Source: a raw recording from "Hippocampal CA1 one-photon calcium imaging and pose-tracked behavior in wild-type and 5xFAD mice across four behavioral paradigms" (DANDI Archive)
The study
An open collection of one-photon miniscope recordings from dorsal hippocampal CA1 of freely moving wild-type and 5xFAD mice in open-field and contextual fear tasks, some with saline or MK-801. It was made for asking how CA1 cells represent place, movement, objects and context across days, genotypes and treatments.

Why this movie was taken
One of many sessions, not chosen for its content. Wild-type male H01, 7 months, no drug stated, explores a round 98 cm arena with black, white and striped floor sectors, a week after a session on a plain floor. GCaMP6s (AAV, CAG promoter) brightens as calcium rises in active neurons. Left: fluorescence, fixed contrast. Right: local dF/F above each pixel's 30th percentile, diffuse background removed, black 0 to white +14.2%; field-wide changes show only on the left. The clip covers 59.52 s from 337 s into the session: 169 frames, about 0.35 s apart, each averaging 7 raw frames, rigidly motion-corrected; 2.53 µm per pixel. Compression leaves blocky texture. The mouse is not shown. Scored: rearing 14.8-15.7 and 54.5-55.4 s; black sectors 0.0-1.6 and 32.2-36.7 s; striped 28.5-32.2 s; by the wall from 39.9 s. Speed is 1-20 cm/s (2 s means).

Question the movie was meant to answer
Which cells change fluorescence, when, and does this relate to position, speed or rearing?

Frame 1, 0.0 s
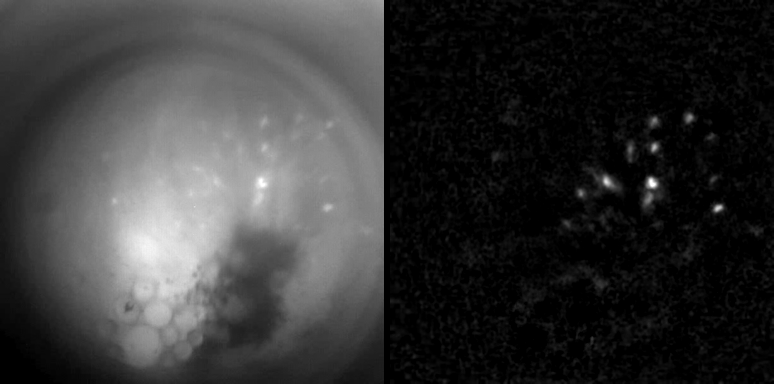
The tissue is dorsal CA1 of a freely moving mouse, viewed from above through a lens. In CA1, densely packed pyramidal cells integrate input from CA3 and entorhinal cortex under the control of local interneurons. Many pyramidal cells fire in bursts when the animal crosses a particular place, while others vary with speed or context, so only a small fraction is usually active at once. Spikes open voltage-gated calcium channels, and GCaMP6s brightens as calcium enters. Its decay takes around a second or more, so each signal outlasts the firing behind it. The CAG promoter is not restricted to pyramidal cells, so cell type is not certain here.

The session asks whether cells follow position, floor pattern, speed or rearing now that the familiar arena has patterned sectors.

At the start, with the mouse on a black sector, about ten compact sources stand above their own baselines, the strongest close to a dimmer, elongated neighbour. They are probably somata, with the elongated ones perhaps including dendrite or overlapping cells. Most of the remaining field is quiet, which fits sparse activity, although the dark patch and rounded bodies, possibly bubbles, may hide cells. These cells may have fired before the clip began, so one frame cannot tie them to the black floor.

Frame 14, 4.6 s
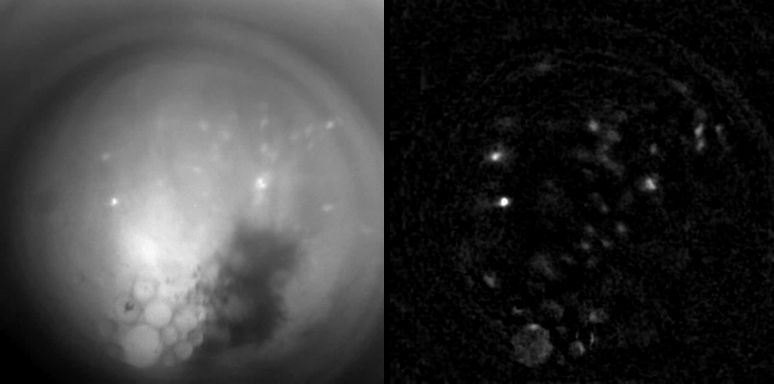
CA1 activity passes from one small group of cells to another. The central-right group is bright together at 0.7-1.4 s, while the mouse is on black. The brightest cell holds its signal until about 3.5 s and has roughly halved by 4.3 s, whereas its two close neighbours fade sooner. That separate timing suggests the elongated neighbour noted earlier is another cell rather than this cell's dendrite, although overlapping light could mix them.

Two cells on the far left follow different courses. The upper is active from 0.7 s and still bright. The lower flashes at 1.1 s, is back at baseline by 2.5 s, then brightens strongly by 4.6 s, probably from a fresh burst. The mouse averages 20, then 3, then 13 cm/s over these 2 s windows, so the lower cell's firing may rise with running. Calcium extrusion and slow GCaMP6s unbinding probably shape the fading after firing drops.

The mouse left black at 1.6 s and reached the wall at 1.9 s, so the turnover fits place coding, but one crossing cannot separate place from floor, speed or spontaneous bursts. The signal in the bubble-like bodies, with faint rims at the lens edge, is probably residual motion or background, not neuronal firing.

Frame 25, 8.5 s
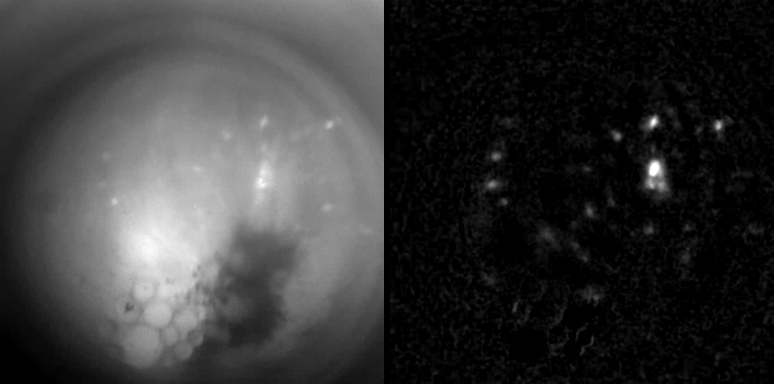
CA1 activity passes through two further groups of cells. By 5.3 s a tight cluster near the field centre switches on, while the central-right cell brightens again with a neighbour beside it. The cluster fades by 7.1 s, as a short burst would.

Between 6.4 and 7.1 s, the cell just above the central-right one rises sharply and stays bright to 8.5 s, outlasting its neighbour, which is weaker by then. Repeated firing probably sustains it, though slow GCaMP6s decay also contributes. The halo may be scattered light or nearby dendrites. Two more cells, one above and one near the right edge, build up more gradually to 8.5 s.

The lower far-left cell loses most of its transient over about 1 s, to 5.7 s, and then only flickers as the mouse slows from an average of 13 to 7 cm/s. It stays visible in raw fluorescence, through high indicator expression or continued low firing.

The mouse is by the wall throughout, on neither black nor striped floor, and does not rear, so those cues alone cannot drive this turnover. Changing position along the wall or speed could, as could internally generated sequences.

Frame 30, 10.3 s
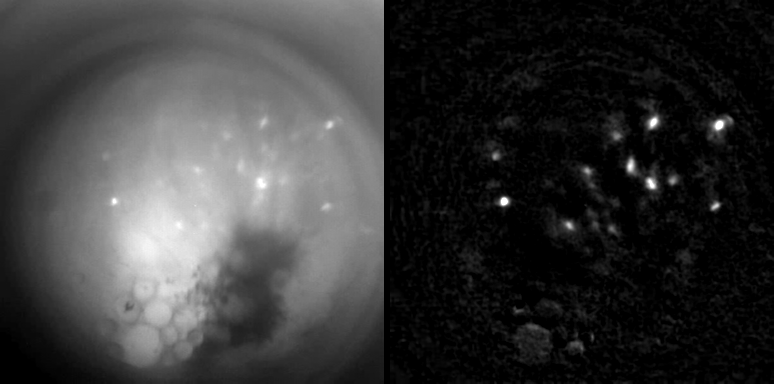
CA1 activity turns over again, this time with one cell's firing reaching its processes. The lower far-left cell, nearly back to baseline at 8.5 s, rises abruptly by 8.9 s, peaks by about 9.2 s and stays bright, so a strong new burst, probably with further spikes, loads it with calcium. A thin, curved line leads away from the soma at 9.2-9.9 s, with a fainter one running outward, and both fade by 10.3 s. They brighten and dim with the soma, which favours neurites invaded by spikes over a vessel edge. Pyramidal apical dendrites run mostly along the viewing axis, so long sideways processes hint at an interneuron without proving it.

The upper central-right cell fades over about 1 s, as expected once firing drops, while its lower neighbour fires again by 9.9 s and cells on either side join by 10.3 s. Central cells and the right-edge cell also strengthen at staggered times, which argues against shared background change. The floor category stays the same and no rearing is scored, but the mouse leaves the wall for the centre zone at 9.0 s and averages 15 cm/s, up from 7. The far-left cell rises with this faster running, while position or internal sequences could drive the others.

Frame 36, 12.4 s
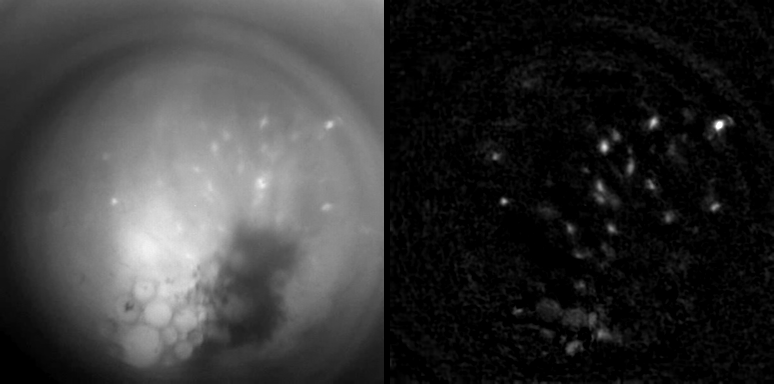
CA1 activity passes to a small group beside the dark patch, then to cells nearer the field centre. One cell at the patch's edge goes from quiet to bright between 10.6 and 11.0 s, peaks near 11.3 s and is faint by 12.0 s, as a single brief burst would produce. Its neighbour just above brightens more gradually, peaks around 11.3-11.7 s and outlasts it, probably through later or more prolonged firing. As both fade, a central pair and a cell above them rise from 11.7 to 12.4 s.

The elongated central-right cell and its lower neighbour decline over about 2 s, consistent with reduced firing and slow indicator decay. The lower far-left cell rebrightens at 11.7 s, suggesting more spikes, then drops sharply. The upper right-edge cell stays near the display ceiling, so changes at its peak may be hidden.

With no rearing or change in floor category, this turnover fits successive place fields, but speed or internal sequences could also drive it.

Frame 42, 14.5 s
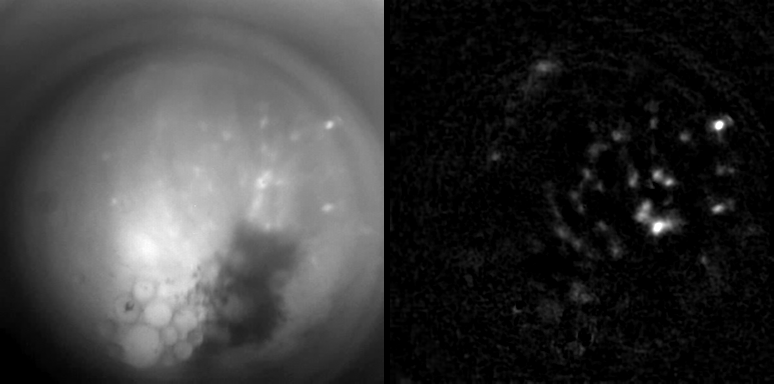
CA1 activity moves from a central cell to a cluster at the dark patch's upper edge. The central cell jumps to a peak by 12.8 s, then fades over about 1.5 s, as expected for a short burst followed by slow GCaMP6s decay. A short tail beside it may be dendrite or an overlapping neighbour. At 13.5 s a new cell appears against a weaker neighbour and reaches near the display ceiling by 13.8-14.2 s. A third joins by 14.2 s, and a pair beside the central-right cell brightens by 14.5 s, each step probably reflecting fresh spikes.

A curved line left of centre emerges around 13.1 s while the lower far-left cell is dim. It lies well away from that cell's own process, so it is a separate structure, perhaps another neurite or a vessel edge exposed by slight movement, and it says nothing against the earlier neurite reading.

The cluster begins rising over 1 s before the scored rear at 14.8 s, and shortly after the mouse returns to the wall at 12.7 s. Firing linked to rear preparation is possible, but place, speed or coincidence remain equally open. The lower far-left cell falls silent by 13.1 s as average speed drops to 8 and then 6 cm/s.

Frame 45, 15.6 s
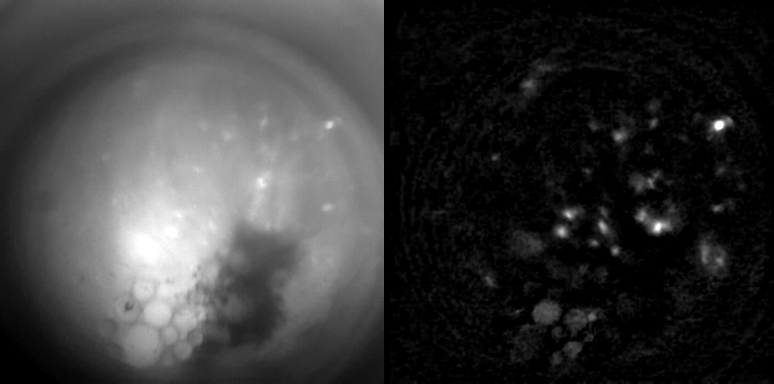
CA1 recruits another set of cells left of centre as the mouse rears by the wall, while the brightest cell at the dark patch's edge stays active and a neighbour there declines. One left-of-centre cell, barely visible at 14.5 s, is bright by 14.9 s, within a frame of the scored rear onset, so a burst probably loaded it with calcium. Two neighbours nearer the centre strengthen over the same interval. By 15.6 s the first cell is fading as another rises just above it, so the recruitment is staggered. Posture could drive this, but one rear cannot separate it from place or slowing.

The faint curved line left of centre weakens by 15.6 s although this cell is still active, so it does not simply follow the cell's firing; a vessel edge or slight movement remains possible.

Raw fluorescence also rises broadly around the bright region, and the bubble-like bodies and a diffuse patch near the right edge brighten. Shared neuropil activity could contribute, but brightening bubbles point to background light, or a focus or blood-volume shift during the rear. The sharp, separately timed cells are more likely neuronal.

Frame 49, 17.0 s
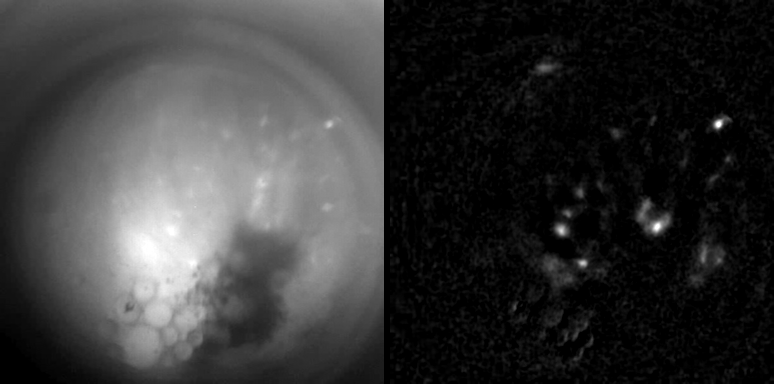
CA1 activity narrows to fewer cells once the rear ends at 15.7 s, but some of these fire again. The lower left-of-centre cell, recruited around rear onset, dims by 15.9 s, then rebrightens to a peak near 16.7 s. That probably reflects a new burst, so its firing is not confined to rearing. Its upper neighbour and the central cells fade by 17.0 s, as slow GCaMP6s decay would produce after firing drops. The pair at the dark patch's edge strengthens again by 16.7 s, while a cell just above the bubbles appears abruptly at 17.0 s, probably from fresh spikes.

The bubbles lose most of their brightening after 15.9 s, leaving edge crescents that suggest slight movement, and the raw background falls too. This reversal supports an optical or blood-volume change around the rear. A diffuse band above the bubbles appears at 15.9 s and then shrinks; it could be neuropil, out-of-focus cells or a vessel, and its source remains uncertain.

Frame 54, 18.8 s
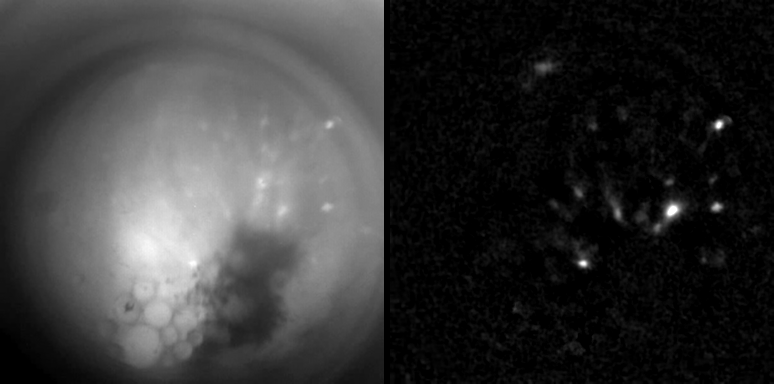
CA1 activity shifts from left of centre toward the dark patch's edge and the right side, with neighbouring cells firing at different times. The cell just above the bubbles nears the display ceiling by 17.4 s, then dims only slowly to 18.8 s, so further spikes probably top up its slowly decaying GCaMP6s signal. The lower left-of-centre cell fades meanwhile, and the cell above it peaks around 17.4 s before weakening.

At the patch's edge, the lower cell declines while its upper-right neighbour rises sharply from 18.1 to 18.8 s, probably from a fresh burst. A right-side cell brightens over the same interval. A central streak appears at 18.8 s, lower than a source that faded by 18.4 s; it could be a second cell or dendrite.

The bubble edges and diffuse patches mostly fade, consistent with optical disturbance settling, while these cells still rise. The mouse averages only 1-2 cm/s here, with no rear or floor change scored, so it can have moved only a few centimetres. Successive place-field crossings therefore explain this turnover poorly. Internal sequences, head turning or bursts during near-immobility are more likely. The lower far-left cell, active in earlier running, stays silent.

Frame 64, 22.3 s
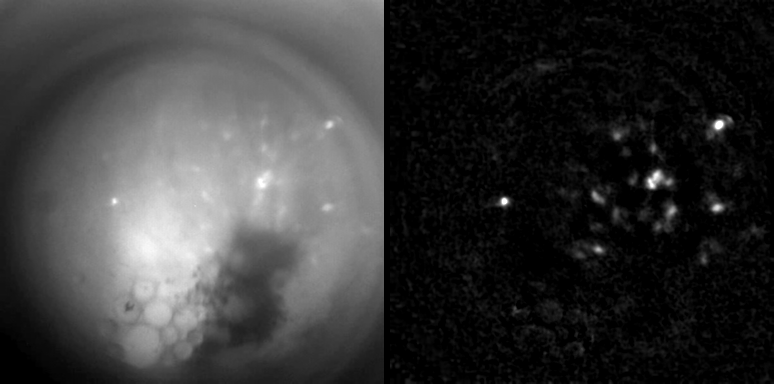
One far-left cell fires strongly as the mouse speeds up, while the active cells elsewhere in CA1 keep changing. The lower far-left cell was silent through the preceding slow spell. Dark at 20.9 s, it is bright by 21.3 s, peaks near 21.6 s and is still strong at 22.3 s, as average speed goes from 1 to 10 cm/s. Two thin lines leave the soma at 21.3-21.6 s, one running outward and one curving away about 80 µm along its course, and have mostly faded by 22.3 s. Lines reappearing with its firing strengthen the neurite reading, and processes running sideways favour an interneuron without proving it.

The curved line left of centre reappears at 19.5-20.5 s while this cell is dark, so it is a separate structure, perhaps a neurite or vessel edge.

The cell above the bubbles loses its signal between 18.8 and 20.2 s, falling by half in about 0.6 s, as indicator decay after firing stops could produce. Near the patch, the brighter signal passes from the upper cell to the lower and back by 21.3 s; the central-right cluster surges by 22.3 s, probably from fresh spikes. No rear or marked floor is scored. Speed is a good candidate for the far-left cell, while the other cells' drive stays open.

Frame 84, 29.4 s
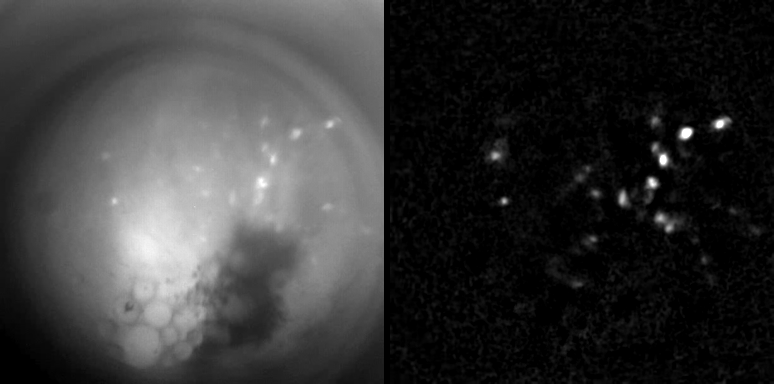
CA1 activity concentrates on the right side, where neighbouring cells take over from one another before and around entry to the striped sector at 28.5 s. The central-right cell outlasts its neighbours, and the cell above it builds to a tailed peak by 25.9-27.3 s, then fades. A different cell, bright where that tail ended, switches on at 29.1 s, so the tail was probably partly this neighbour's light rather than purely dendrite. Its onset about 0.6 s after entry makes it a candidate for striped-floor or place coding, but one crossing cannot decide. The upper-right cell fires twice: it peaks near 26.9 s, falls to under a third by 28.0 s, then bursts again from 28.3 s and stays bright to 29.4 s. Its first burst came well before the stripes. The second starts within a frame of entry, so floor could still contribute to that one.

The lower far-left cell fades to nothing by 23.4 s, with the mouse averaging 3 cm/s, and is bright again from 24.1 s as the average rises to 12 cm/s, with its curved process visible. It fades again during 26-28 s at 5 cm/s. Firing that follows running explains this better than focus. Its upper neighbour fires separately, peaking near 24.4 and 28.3 s.

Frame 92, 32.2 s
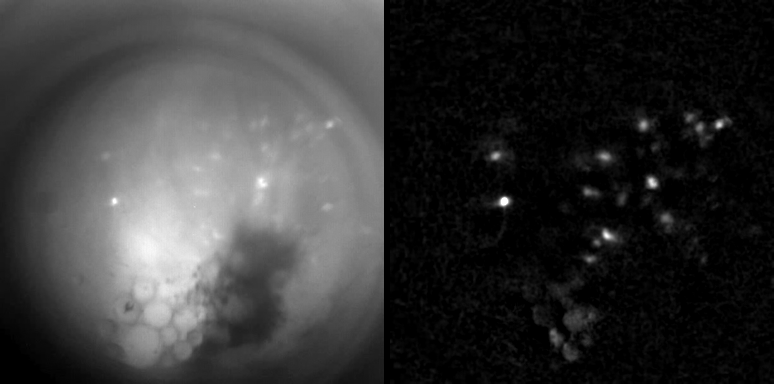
CA1 activity leaves the upper right and moves to far-left and central cells while the mouse is still on stripes. The upper-right cell that had burst around stripe entry dims from 29.8 s and is nearly gone by 31.5 s, as two neighbours brighten moderately. The cell that switched on just after entry, tightly spaced above the central-right one, fades over about 1 s, to 30.8 s, as expected of slow GCaMP6s decay. Floor pattern alone therefore sustains neither cell's firing, though a small place field or brief entry response could explain them.

The lower far-left cell, silent at 30.1 s, climbs to near the display ceiling by 31.2 s and stays there, probably through repeated spikes. Its curved line appears with it, again favouring a neurite. The elongated cell lengthens at 30.8-31.2 s, which could be dendrite or an overlapping neighbour, then fades.

A cell at the dark patch's edge begins rising by 31.9 s, just before black-sector entry. At 32.2 s several central cells strengthen as the bubbles brighten, so an optical shift may inflate that step; without a scored rear, such shifts are not specific to rearing.

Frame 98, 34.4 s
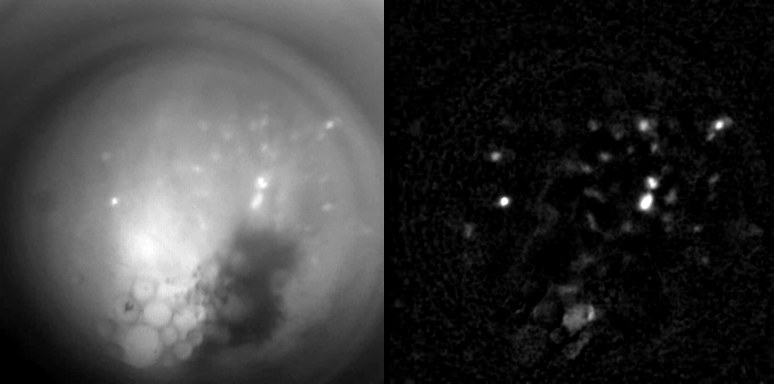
CA1 activity shifts into the central-right cluster as the mouse enters a black sector, with neighbouring cells firing in sequence. The cell at the cluster's lower right, faint at 32.2 s, surges by 32.6 s and fades over roughly 1.5 s, consistent with one brief burst followed by GCaMP6s decay. The cell just below the persistent central-right one then rises from 33.3 s to the display ceiling by 33.7 s and stays there to 34.4 s, probably through repeated spikes, while a right-hand neighbour flares at 33.7 s and weakens.

At the dark patch's edge, the upper cell fades first and the lower one briefly rebrightens at 33.3 s, again showing separate firing. Members of the central-right cluster were active during the opening black visit, but also off black, so black floor is not required; place or speed remain open.

The bubbles brighten at 32.6-32.9 s, then mostly dim, and faint curved lines emerge near the centre. Vessel edges during a small shift probably explain those lines, but not the staggered bursts.

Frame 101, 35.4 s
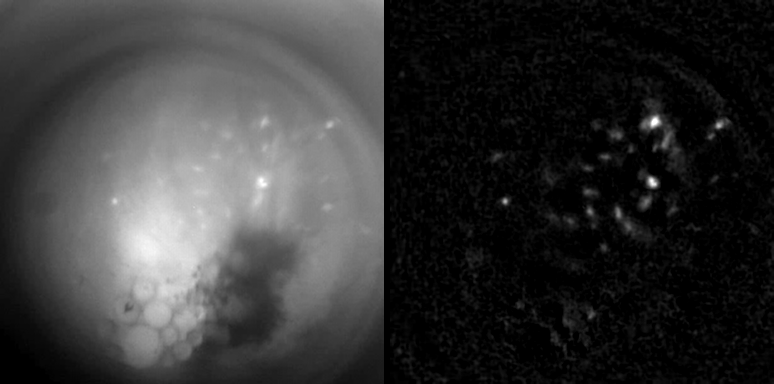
CA1 activity passes between adjacent cells in the upper right while several earlier bursts wind down, all with the mouse still on black. The upper-right cell active at 34.4 s gains a neighbour immediately to its right by 34.7 s. The neighbour is the stronger of the two by 35.1 s and remains bright as the first fades, so two cells probably burst in turn. The floor pattern alone therefore does not set which of them fires.

The cell below the persistent central-right one falls from the display ceiling to a weak signal by 35.4 s, probably through reduced firing and indicator decay, while the persistent cell stays bright. Both far-left cells and the right-edge cell also dim. The bubbles fade and the lens rim appears over the same second, so an optical shift may exaggerate this shared decline.

Diffuse streaks emerge below the upper-right pair and at the dark patch's upper edge. They could be dendrites, out-of-focus cells or vessel edges; their timing with the rim makes a neuronal source uncertain.

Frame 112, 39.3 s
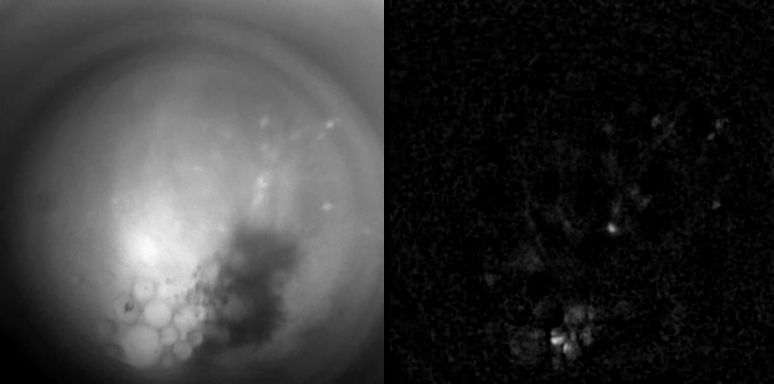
CA1 activity thins to very few cells as the mouse slows and leaves the black sector at 36.7 s. The persistent central-right cell, still bright at 36.1 s, has nearly lost its transient by 36.8 s. Its firing probably stopped around the exit, but it was also active off black, so the floor alone does not explain it. The upper-right cell instead fades gradually over about 2 s, consistent with tapering firing and slow GCaMP6s decay.

Two central cells outlast it briefly. Then a cell at the dark patch's upper edge, not visible at 37.2 s, is bright by 37.6 s, peaks near 37.9 s and is fading by 38.6 s, consistent with one burst after leaving black. Place or an internally generated burst could drive it.

The lower far-left cell rebrightens at 37.2-37.6 s but is lost by 38.3-38.6 s. Its raw signal is still no dimmer than during earlier silent spells. Average speed has fallen from 12 to 6 and then 4 cm/s, which fits the pairing of this cell with running. The bubbles brighten only from about 38.6 s, after most cells have faded, so that change cannot explain the onset of the quiet. A real drop in firing is the simpler reading, although some tissue shift cannot be excluded.

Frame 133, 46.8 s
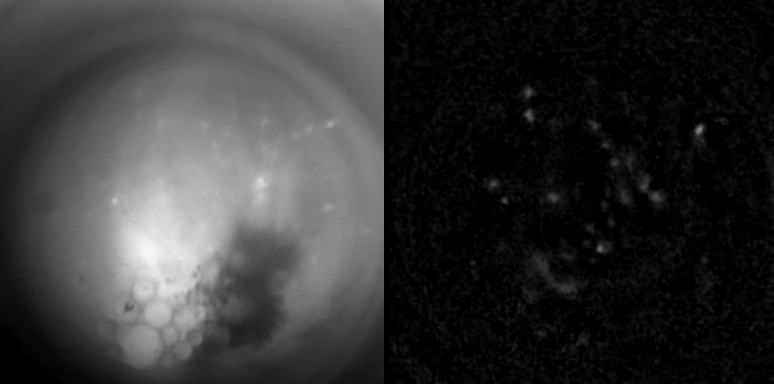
CA1 activity partly recovers from its lull and passes through several small groups of cells as the mouse returns to the wall at 39.9 s. The lower far-left cell is bright from 40.0 s, with two upper cells, as average speed jumps from 4 to 16 cm/s; part of its curved process is visible. A wider set of central cells joins by 41.8 s, when the right-edge cell also strengthens. By 44.3 s one central cell dominates, then two cells at the dark patch's edge appear at 45.3 s. By 46.8 s activity includes a separate upper-left pair and the right-edge cell's inner neighbour. Being near a wall therefore does not sustain any one group, and from 42 s the mouse averages only 1-2 cm/s, so successive places along it are a weak explanation for the later turnover.

The lower far-left cell nearly disappears by 43.2 s, as running stops, but flashes again at 44.6-46.1 s at about 2 cm/s, an exception to its link with speed. This flash is weaker than its running bursts, so a faint process would be hard to see and its absence says little.

The far-left and upper cells return at 40.0-40.4 s while the bubbles are still bright, so bubble brightness did not hide them. A diffuse crescent just above the bubbles, clear at 46.8 s, could be neuropil, out-of-focus cells or a vessel.

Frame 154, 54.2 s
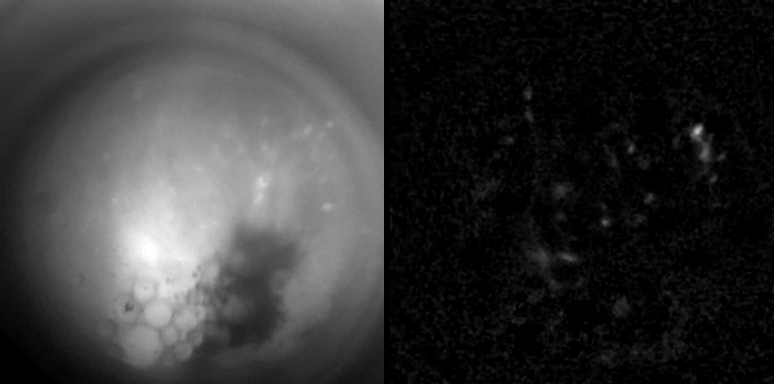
CA1 activity is sparse and settles onto a few persistent cells, with brief bursts passing between them as the mouse stays almost still by the wall at 1-2 cm/s. The right-edge cell's inner neighbour recurs: weak at 49.2 s, strongest at 50.3 s, dimmer, then brighter again by 54.2 s. Repeated bursts probably renew its signal, as one GCaMP6s transient would have faded. By contrast, a cell just above the dark patch flares at 49.2 s with an upper central cell, and both are nearly gone by 50.3 s, suggesting short bursts. The upper-left pair holds until 53.1 s, then weakens.

By 54.2 s another cell lights up just below the inner neighbour, before the rear scored at 54.5 s. With so little movement, new place fields are an unlikely cause; rear preparation, head turning or internally generated bursts are possible.

Diffuse patches strengthen at 48.2 s without a rear, so such background changes are not specific to rearing. The lower far-left cell stays silent for most of this immobility. It flickers weakly at 51.7 s as the lens rim and bubble edges emerge, so a tissue or focus shift may contribute. A compact source switches on at 51.0 s beside the diffuse light above the bubbles and persists, so that region may include a cell.

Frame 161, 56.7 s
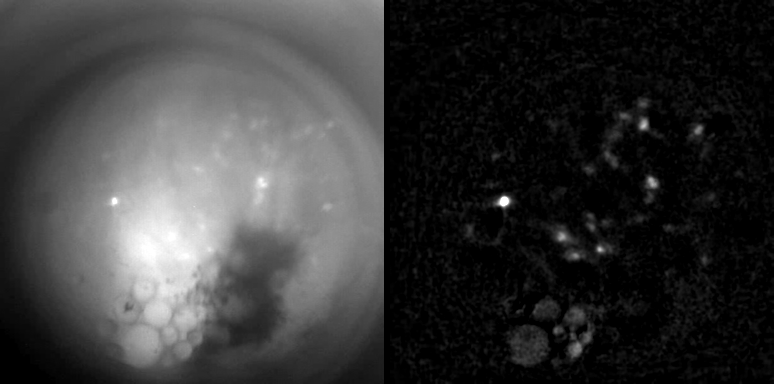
CA1 activity passes from the right edge and the region above the bubbles to far-left and central cells as the rear ends and the mouse starts to run. The compact source above the bubbles flares at 54.6 s, around rear onset, then fades through 56.0 s, consistent with a short burst in a cell. The right-edge cell's inner neighbour peaks at 54.6 s, while smaller cells beside it remain active to about 55.3 s. Rearing could contribute, but both main sources were already active before it.

The lower far-left cell is silent at 55.3 s, bright at 55.6 s and near the display ceiling from 56.0 to 56.7 s. Average speed rises from 1 cm/s before 56 s to 18 cm/s after it, so this strong burst again accompanies running rather than the rear. The curved line that appears with it again favours a neurite. An upper-right cell, then a central group, strengthens by 56.3 s, and the persistent central-right cell follows at 56.7 s, so several cells join as locomotion resumes.

The bubbles brighten mainly after this rear, so an optical shift may inflate the late rises; their staggered timing still suggests separate firing.

